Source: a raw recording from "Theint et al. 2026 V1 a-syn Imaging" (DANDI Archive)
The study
The authors inject V1 of Thy1-jRGECO1a mice with alpha-synuclein pre-formed fibrils, which seed aggregates in neurons as in Lewy body dementias, or with a control solution, and image the awake mice through a cranial window over the following months.

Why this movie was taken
It is one of many recordings collected to compare spontaneous and visually evoked activity; nobody chose it for what it shows, and it may be uneventful. Mouse 899, awake and head-fixed in front of a black screen, upper layers of V1, 2 months after injection; the file does not say whether fibrils or control were injected. No stimulus is listed. The red calcium indicator jRGECO1a brightens in neurons and their processes when they fire; it does not report aggregates. Left: fluorescence, fixed contrast. Right: rise above baseline (dF/F against each pixel's 30th percentile in the clip), black 0% to white +63%; faint flickering grain is photon noise. Single imaging plane, 1.1 µm per pixel, each panel about 410 µm wide. 150 frames, 0.4 s apart (4 raw frames averaged, so brief events are blurred), 0 to 59.6 s, an excerpt of a longer recording. Rigidly aligned in the plane; motion in depth remains, and bleaching is not corrected.

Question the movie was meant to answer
How much spontaneous activity do neurons and their processes in this field show without a visual stimulus, where and when, and does it differ between fibril-injected and control mice (which one clip cannot settle)?

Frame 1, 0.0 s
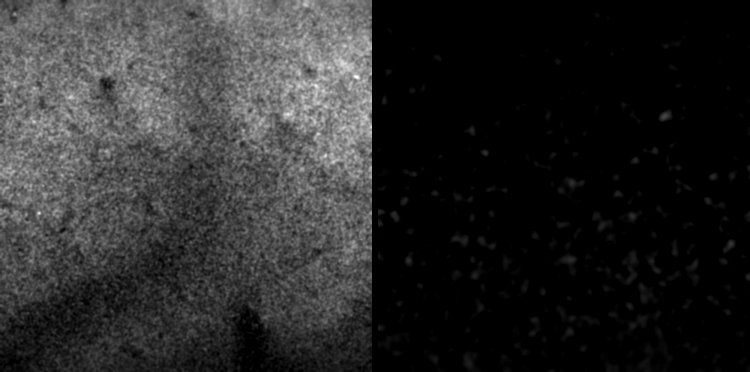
This is a thin slice of upper-layer V1 in an awake mouse, where dendrites, axons and synapses of pyramidal neurons expressing jRGECO1a under Thy1 are packed together. When a neuron fires, calcium enters through voltage-gated channels, binds the indicator and brightens it; pumps and exchangers then clear the calcium. In V1 neurons of Thy1-jRGECO1a mice the signal halves in about 110 to 180 ms (PMC6181368, anesthetized mice), so little of a single brief burst should survive one 0.4 s step. Even without a stimulus, awake cortex normally shows sparse firing and shared fluctuations tied to arousal and movement. The recording asks how much of this activity occurs here. Fibril-seeded alpha-synuclein could alter it by disturbing synapses or excitability, but this mouse's treatment is unknown and aggregates are not reported.

The tissue looks mostly like neuropil, with a diffuse glow from processes too fine to resolve and few distinct cell bodies. The broad dark bands are probably shadows of surface vessels that absorb light, and the small dark spots may be vessels in cross-section or unlabelled somata.

At this moment the network is quiet: the neuropil lies slightly below its baseline level almost everywhere. One faint compact spot stands above its surroundings and could be a weakly active soma or process; the other specks are densest where the tissue is dim, as photon noise would be.

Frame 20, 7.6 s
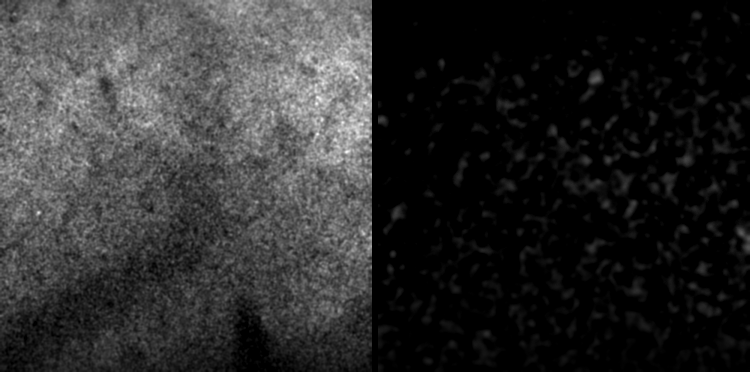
The network has left its quiet baseline and fired in brief, shared bouts. A diffuse rise of a few percent spread through the neuropil at 2.4 s, a patchier one appeared at 4.0 s mainly beyond the wedge-shaped vessel shadow, and a stronger bout ran from 5.6 to 6.8 s before the field dropped below baseline by 7.2 s. Neuropil pools calcium from many dendrites and axons, so this probably reflects a common drive, such as arousal or movement. The fine structure softens slightly at 5.2 s, just before the strong bout, so the animal may have moved as it began.

Individual units stand out from that background. Two compact spots, about the size of thick dendrites or small somata, were active at 4.0 s. One of them fired again at 5.6 s, when it was the brightest unit as the neuropil started to rise, and several others joined over the next second, along with a cluster of processes near the lateral edge. Their staggered timing favours real firing over a uniform shift. One unit active since 6.0 s is still faintly raised now. That is several half-decay times, so it has probably kept firing weakly rather than only clearing calcium.

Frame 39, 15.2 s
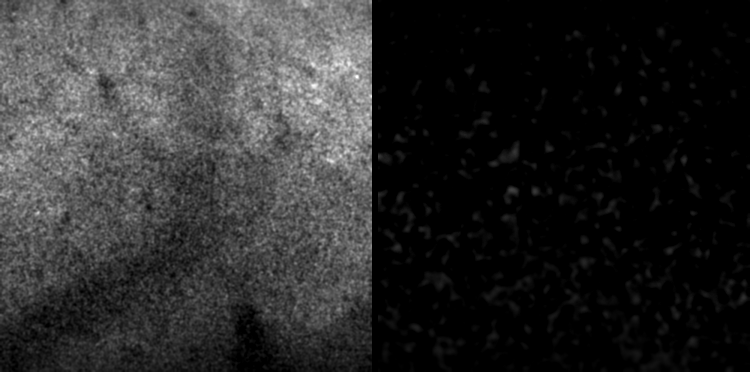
The network cycled between quiet and shared activity again, and different units took part each time. A compact soma- or dendrite-sized unit was active at 8.8 s and again at 10.0 s, and a second one near the lateral edge, also active in the previous bout, was bright at 9.6 and 10.0 s. Signals lasting this long outlive single brief bursts, so these units probably fired repeatedly. By 11.2 s both units and the neuropil were back near or below baseline.

The neuropil then rose from 12.4 s and peaked at 14.0 s, the strongest shared signal of this interval. One unit stayed bright throughout, from 12.4 to 14.0 s, while others appeared only briefly. That suggests one neuron or dendrite held in a sustained run of firing inside a bout that recruited the rest only momentarily, as a common drive acting on cells of different excitability might do.

The neuropil fell below baseline by 14.8 s and is still low now. The drop took about two frames, which ordinary calcium clearance can explain once firing stops, and the fine structure stays as sharp as before, so a real pause is more likely than a change of focus.

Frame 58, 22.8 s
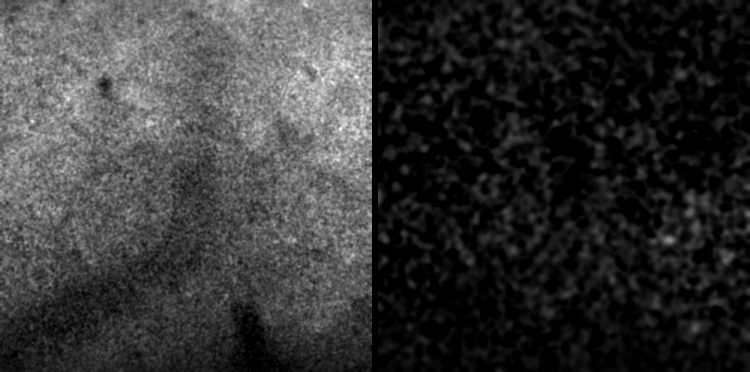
The network went through a long shared bout and then a second one. The neuropil rose by 16.4 s with several scattered soma- or dendrite-sized units, stayed moderately raised for almost 2 s after those units had faded, and then climbed to its peak, about 15%, at 18.4 s. A shared drive held for this long requires continued firing of many processes, because the indicator clears within a fraction of a second.

As that bout was ending, at 18.8 s, a compact unit about 12 µm across, the size of a soma, became its brightest member. At 19.2 s the neuropil had fallen below baseline but this unit was still raised, weaker than before. It was therefore recruited within the bout and outlasted it, through residual calcium or a few more spikes.

The second bout was more regional. A patch of neuropil beyond the wedge-shaped vessel shadow was slightly raised from 19.6 to 20.8 s, the rise became widespread but uneven from 21.2 s, peaked at 22.4 s, and the same patch, with one small bright spot, outlasts the rest now. Neighbouring neurons sharing input could produce this, although tissue tilting in depth could also make one side brighter.

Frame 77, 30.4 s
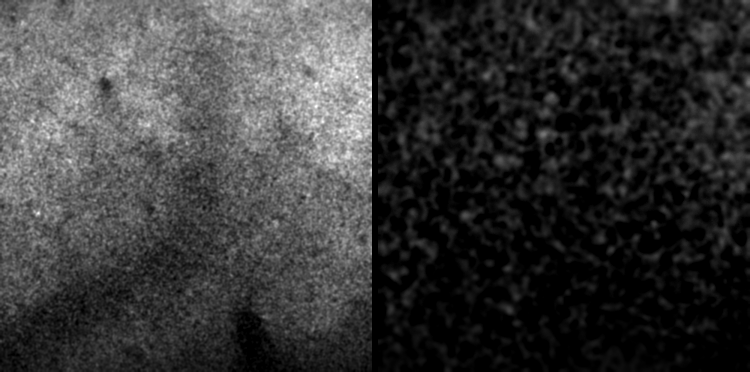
The network kept switching between brief shared rises and near-silence, with activity weighted to different parts of the field. After a lull at 23.6 s, a rise at 24.0 s was two to three times as strong beyond the wedge-shaped vessel shadow as across the far side. Two compact units, one beside that shadow and one farther away, fired with it, and at 24.4 s several more lit up within the strong patch. By 25.2 s most of the field was near or below baseline.

The neuropil then alternated almost frame by frame: up at 26.4 s, to the lowest level so far at 26.8 s, up at 27.2 s with one bright unit near the lateral edge, down at 27.6 s, and up strongly at 28.0 s. Such jitter suggests short bursts of shared input, each cleared before the next; falls this fast are near the limit for the indicator, so small movements could add to them. The 28.0 s rise and another at 30.0 s were strongest on the opposite side of the field from the 24.0 s rise, with few distinct units at 28.0 s.

This swap suggests that local groups are recruited unevenly, though a tilt in depth could mimic it. A weaker rise at 29.2 s carried a few compact units. They have faded now, leaving weak, patchy neuropil activity.

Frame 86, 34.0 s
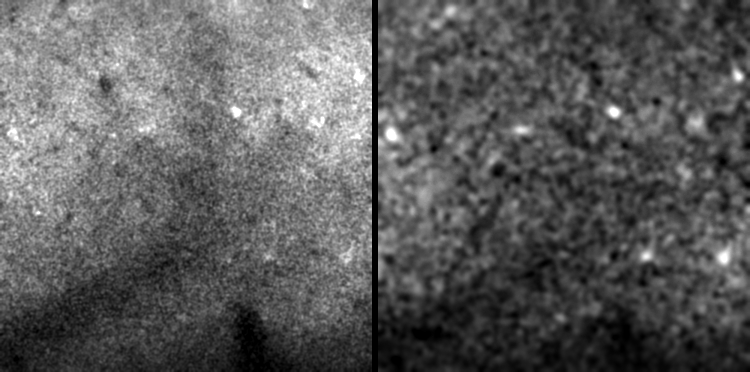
The network has just entered a strong shared bout that recruits many units almost together. At 31.2 s the neuropil was near baseline while one compact unit stood out, tentative evidence of firing outside the shared drive, since it was modest and the neuropil began to rise in the next frame. That rise, from 31.6 to 32.0 s, was mainly in the half of the field away from the large vessel shadows, and was gone by 32.8 s.

The neuropil was then raised broadly by 33.6 s, with one soma-sized unit clearly active in the same place as the unit that outlasted the 18.8 s bout. Within the next 0.4 s the neuropil roughly doubled its rise, to about 21% and almost evenly across the field. At least seven other soma- or dendrite-sized units lit up, scattered across the field, while that first unit dimmed. One of the seven sits where a unit fired at 8.8 and 10.0 s, so some neurons or dendrites are recruited again by separate bouts. This order suggests a common drive, perhaps arousal or movement, that pushed selected neurons to fire strongly once it grew. The sharp, separate units and unchanged fine structure fit firing better than a change of focus.

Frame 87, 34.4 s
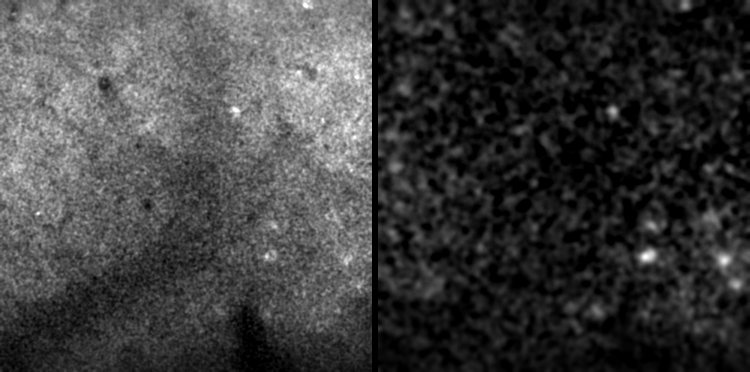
The shared bout ends across most of the field within 0.4 s, while a few neurons keep firing. The neuropil falls to about a third of its 34.0 s rise, and the units near the lateral edges and the short, process-like one nearly vanish. Ordinary calcium clearance can do this: in Thy1-jRGECO1a neurons the signal halves in about 110 to 180 ms (PMC6181368), leaving roughly a tenth to a fifth after one frame if firing stops. The fine structure is as sharp as before, so nothing points to a change of focus as the main cause.

Two units near the wedge-shaped vessel shadow stay bright against this fall, and so does a third nearer the middle of the field. One strengthens and now shows as a ring about 10 µm across, which suggests a soma with indicator in its cytoplasm and a dark nucleus. Weaker neighbours appear beside the two near the shadow. Because a signal from spikes at 34.0 s alone should have dropped steeply by now, these neurons have probably fired again, perhaps through local connections or input shared by that group.

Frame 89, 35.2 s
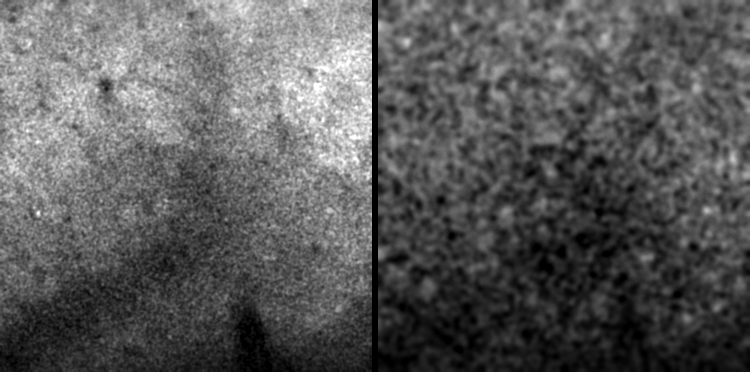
The group of neurons that outlasted the bout has now stopped firing, and a new shared rise is building without them. By 34.8 s the ring-like soma and the other bright units have almost vanished. With a half-decay of 110 to 180 ms, one frame of silence is enough for this, so the loss fits the end of firing. The fine structure stays sharp and the vessels stay in place, so a depth shift is not needed to explain it.

The neuropil is raised about equally across the field at 34.8 s and brighter at 35.2 s, when the increase is larger in the half away from the large vessel shadows. In the dim, shadowed tissue, light from outside the plane dilutes any rise, so part of that contrast may be optical. Renewed shared input to many processes is the likeliest source. No unit stands out as strongly as at 34.0 or 34.4 s, which suggests that this drive is spread over many axons and dendrites, or that the neurons that fired most strongly are temporarily less excitable.

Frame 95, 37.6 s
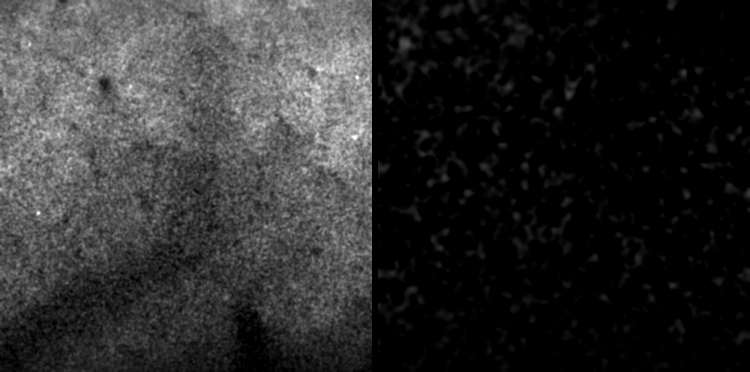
The network peaked in its strongest shared bout so far at 36.0 s, with the neuropil up by about 31%, and has now fallen to near-silence. A unit near the lateral edge was already raised at 35.6 s, before the surge, and stayed raised through 36.8 s. Another, deeper in the field, lit up at 36.0 s and grew brighter at 36.4 s while the neuropil around it dropped by more than half. An increase against a falling background is good evidence of local firing, since neither calcium clearance nor a uniform brightness change could produce it.

The neuropil partly recovered at 36.8 s. At 37.2 s a unit about 25 µm from the first edge unit brightened as the neuropil faded. It was also faintly raised at 35.2 s, so neighbouring neurons or dendrites there probably take turns firing.

Nearly the whole field is now at or below baseline, after losing its remaining 10% rise in one 0.4 s step. The indicator's fast decay allows this if shared input has paused, and the fine structure shows no loss of focus.

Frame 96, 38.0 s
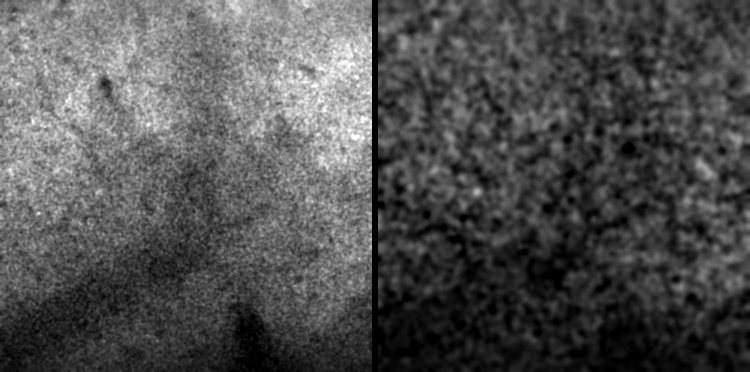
Shared activity returns within 0.4 s of the near-silence at 37.6 s: the neuropil rises by roughly 15% in every part of the field, including the half with the large vessel shadows. A common drive reaching many axons and dendrites at once would give such an even rise, and the indicator brightens fast enough to follow it. The fine structure is equally sharp in both frames, so the 37.6 s pause was probably real and the rise is probably renewed input, though a small shift in depth cannot be excluded. Thin dark curved lines within the raised neuropil are probably small vessels, which carry no indicator and so do not brighten with the tissue around them.

Few units stand out. A short, elongated one toward the lateral edge and a small compact one on the opposite side of the field are modestly brighter than the neuropil around them. They could be a process and a small dendrite or soma starting to fire, but a single frame cannot establish that. There is no strong recruitment like that at 34.0 s, so shared input and strong firing of individual units do not always rise together.

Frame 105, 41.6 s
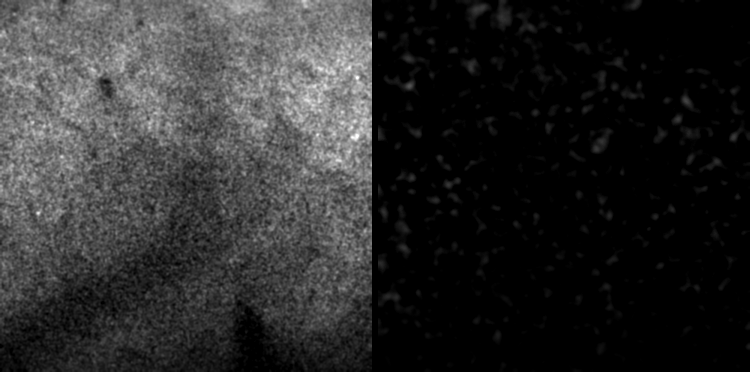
The network went through a broad shared bout and has now fallen to near-silence, while a few local units outlasted the shared part. The neuropil rise at 38.0 s had mostly gone by 38.4 s, but it returned at 38.8 s and stayed high, near 25%, at 39.2 and 39.6 s with few distinct units. By 40.0 s a compact, soma- or dendrite-sized unit far from the large vessel shadows was strongly active, bright even in the resting fluorescence. It stayed bright in the same place at 40.4 and 40.8 s, although the surrounding neuropil dropped sharply by 40.8 s. Over 0.8 s a single brief burst would have decayed almost completely, so this unit probably kept firing.

A second unit, deeper in the field, was clear at 40.4 and 40.8 s. A faint, roughly soma-sized oval remains there now, which suggests a neuron with weak continued firing.

Almost everything else is at or below baseline, so shared input has probably paused. The fall from 41.2 s took one frame, which the indicator's decay allows, and the fine structure does not blur with it.

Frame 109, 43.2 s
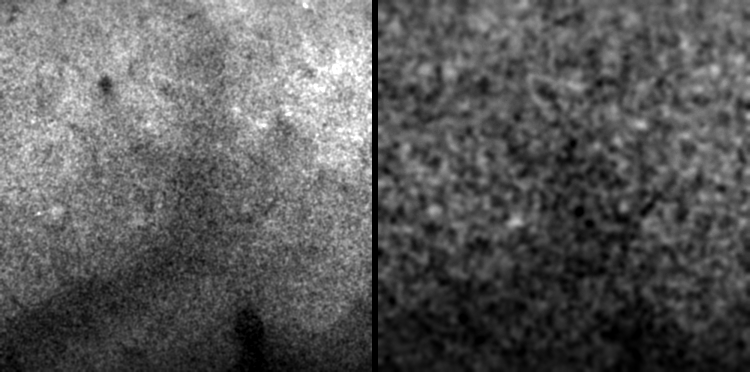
Shared activity is arriving in short pulses separated by near-silence. The field is quieter still at 42.0 s, brightens by 42.4 s mainly away from the large vessel shadows, drops by 42.8 s, then rises more strongly and widely now. In Thy1-jRGECO1a neurons the signal halves in about 110 to 180 ms (PMC6181368), so a pulse of input lasting one frame can appear and mostly clear by the next. The swings can therefore be firing and clearance at the limit of this frame rate. Small movements may add to them, but the fine structure gives no sign of a large shift. The mouse's arousal or small movements could set this rhythm, but neither was recorded here.

Local evidence is weaker. The oval, probably a neuron, leaves a faint spot in nearly the same place at 42.0 and 42.8 s, close to the noise, which could be occasional spikes. Now a few other compact units stand slightly above the neuropil, one of them where a unit fired at 4.0 s, and a thin curved structure appears that may be a process. They may be starting to fire with the shared input.

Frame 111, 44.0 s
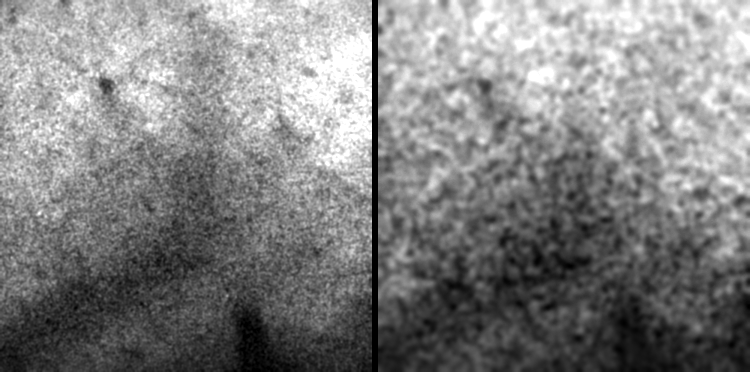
The neuropil makes the strongest rise of the clip so far, about 38% across the field, probably a surge of shared input to many axons and dendrites. It builds on activity that was already high at 43.2 and 43.6 s, and it is graded: more than 40% away from the large vessel shadows, highest at the far edge, and under 30% in the shadowed half. Light from outside the plane dilutes changes in shadowed tissue, which accounts for part of this gradient. The fine structure keeps its sharpness and the main dark spot stays in place, so a change of focus is unlikely to be the main cause, although a slight tilt could steepen the gradient. Arousal or movement could drive such a surge.

Local firing is harder to separate from it. Near where the thin curved structure lay at 43.2 s, a compact unit stood out at 43.6 s, while the surrounding neuropil was slightly lower, and a broader patch is bright there now. This may be a soma or dendrite with its neighbours, but much of the tissue is equally bright. Another unit, deeper in the field, was raised at 43.2 and 43.6 s and no longer stands out, either because it stopped or because the surge hides it.

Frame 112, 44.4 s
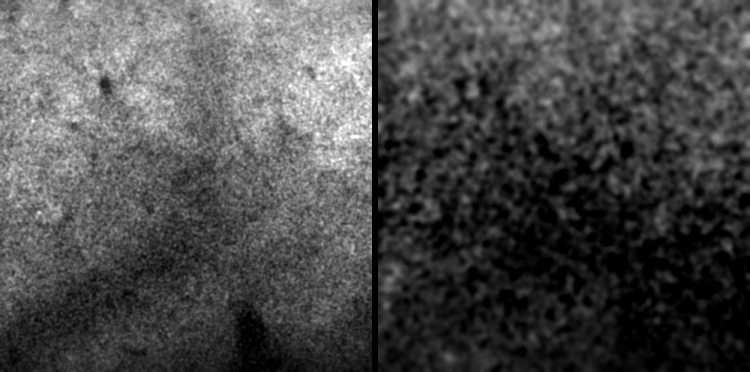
The shared surge has ended, and the neuropil loses most of it within 0.4 s, from about 38% to 13%. Pumps and exchangers can account for this: with a half-decay of 110 to 180 ms, a tenth to a fifth of the signal would remain after one frame of complete silence, so what remains is, if anything, more than simple clearance would leave. Some firing has therefore probably continued. The fine structure is as sharp as at 44.0 s, so there is no sign that the tissue moved out of and back into focus.

The remaining rise is strongest toward the far edge, where the surge was greatest, and is near baseline in much of the shadowed half. It could be residual calcium in many processes or a weaker continuing drive to the same region.

No unit clearly outlasts the fall. The broad patch near the main dark spot fades with its surroundings, so it was probably part of the shared neuropil signal rather than separate local firing. A few short, faint structures remain, but they barely exceed the noise.

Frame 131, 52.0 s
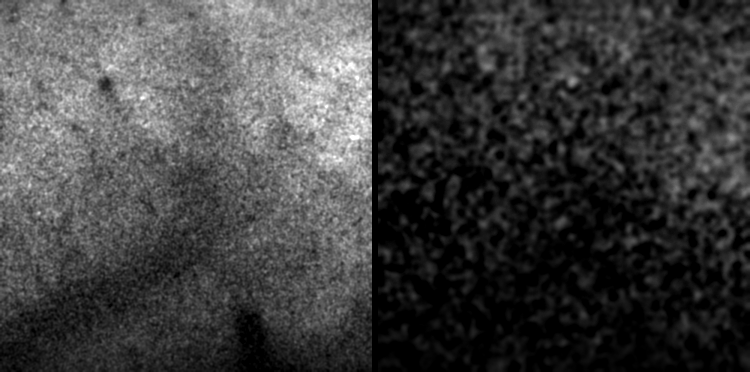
The network went through two more shared rises separated by a lull, each with clear local firing. From 44.8 to 45.6 s almost the whole field lay below baseline, except for a patch of neuropil beside the wedge-shaped vessel shadow by 45.6 s, a sign that one local group can stay active while the rest is quiet.

By 46.4 s the neuropil was moderately raised, and several compact or elongated units were active by 46.8 s. The bout peaked at 47.6 s, when a unit about 35 µm from the elongated one became intensely bright, even in the resting fluorescence, along with several others. At about 13 µm across it is probably a soma. It was still bright at 48.0 s and nearly gone by 48.4 s, as expected of a burst that stops. One smaller unit was active from 46.4 to 48.0 s, long enough to require repeated firing.

At 50.4 s one edge unit, at a site that also fired at 34.0 s, was the brightest unit of the interval while the neuropil around it was only slightly raised, so it led the second bout or fired apart from it. The neuropil then rose to a peak at 51.6 s, when at least five units were active. Now a weak rise lingers toward one edge, with one small, faint unit left from that group.

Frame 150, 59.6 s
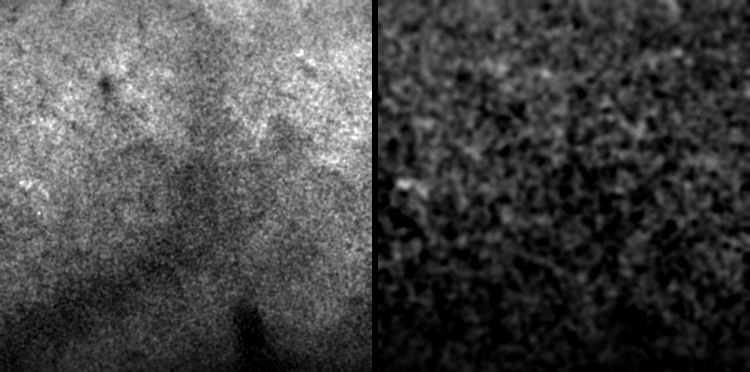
The network kept alternating between near-silence and broad shared rises to the end. Almost the whole field was at or below baseline at 53.2 s, strongly raised at 54.4 s, raised again at 56.8 s, below baseline at 57.6 s and up by about 22% at 58.0 s, one frame later. The main dark spot, probably a vessel, did not darken with the 54.4 s rise, so nothing there points to movement as its cause. Shared input arriving in brief pulses is the likeliest explanation.

Local firing is clear both within and between those rises. A compact unit at the field's edge was intensely bright at 54.4 s, even in the resting fluorescence, and still bright at 54.8 s. Other units fired at 54.8 and 55.6 s, the first while the neuropil was low. At 56.4 s the soma-sized unit active at 18.8 and 33.6 s fired again, so the same neuron is probably recruited at intervals. Beyond the wedge-shaped vessel shadow, a unit raised at 54.4 s was followed at 58.4 s by a brighter one about 14 µm away, probably a neighbouring process or cell.

Now a short, elongated unit near the opposite lateral edge is active, about 20 µm from one that fired at 59.2 s. Local firing thus continues without a stimulus, but this clip cannot reveal a fibril effect.

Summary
Neurons and their processes in upper V1 report firing as calcium entry brightens jRGECO1a, and they dim as pumps and exchangers clear the calcium. Most signal here comes from neuropil, which pools many unresolved dendrites and axons, with few distinct cell bodies. From just below baseline at 0.0 s, the neuropil rose and fell irregularly, often within a second, with broad rises near 6.0, 14.0, 18.4, 28.0, 34.0, 36.0, 44.0, 47.6, 54.4 and 58.0 s and lulls near 11.2, 26.8, 37.6, 42.0, 45.2, 53.2 and 57.6 s. The swings were about 1.7 times larger in the second half, and the largest reached 38%. Shared input, perhaps linked to arousal or movement, is the likeliest source: neuropil in mouse V1 is known to fluctuate coherently over at least 200 µm (PMC5519560). Fast falls do not require motion, because in Thy1-jRGECO1a neurons the signal halves in about 110 to 180 ms (PMC6181368), and fine structure stayed sharp through the largest swings.

Separate soma- or dendrite-sized units, about 7 to 13 µm across, fired sparsely and mostly during the shared rises. Some stayed bright as the neuropil fell (34.4, 36.4, 40.8 s), and a few returned, such as one soma-sized unit at 18.8, 33.6 and 56.4 s. At 59.6 s moderate neuropil activity and a short local unit remained.

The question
The movie answers this partly. Without a listed stimulus, sparse local firing continued throughout the minute, usually in a few units at a time and in at least seven at 34.0 s. About 80 sites fired clearly at least once, around a dozen of them in more than one episode, and they lay across the field, including beside the vessel shadows and at the lateral edge. Units were roughly eight times as frequent in the frames with the highest neuropil signal as in those with the lowest, so local firing and shared input were linked. The best exceptions were units at 36.4 s, which brightened as the neuropil fell, and at 50.4 and 54.8 s, when the neuropil was low. Neuropil signal was strongest away from the large shadows, partly because out-of-plane light dilutes changes in shadowed tissue. A slow shift of the plane over the minute, and small movements that cannot be excluded, leave its exact size uncertain. No firing rates follow from averaged frames. The fibril-control comparison is not answered at all: treatment is unknown and this is one clip. In another seeding model, cortical neurons were more active and more synchronous nine months after fibril injection (PMC8643497), but shared bouts alone cannot identify that here.

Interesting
1. Some units fired while the neuropil was low (50.4, 54.8 s), strengthened as it fell (34.4, 36.4 s) or stayed bright through its fall (40.8 s). Local or selective input could drive them independently of global state. Confidence is moderate, since they may be somata or dendrites. Segmenting units, subtracting surrounding neuropil and imaging several planes at full rate would test this.

2. Shared input seems to come in pulses as short as one 0.4 s frame (26.4 to 28.0, 42.0 to 43.2, 57.6 to 58.0 s). Three other spontaneous recordings of the set also swing within a frame or two, though less strongly. Fluctuating arousal or small movements could pace them; axial motion could add a small part. Confidence is moderate. Full-rate imaging with pupil and locomotion recording and a calcium-independent fluorophore would separate these.

3. Activity shifted between regions: up to 24.4 s rises were often strongest beyond the wedge-shaped shadow, and from 28.0 s on they were usually strongest on the opposite side. Local groups sharing input could be recruited in turn. Confidence is low, because the plane also drifted slowly over the same minute. Motion-corrected volumetric imaging, testing whether the pattern recurs across sessions, would help.

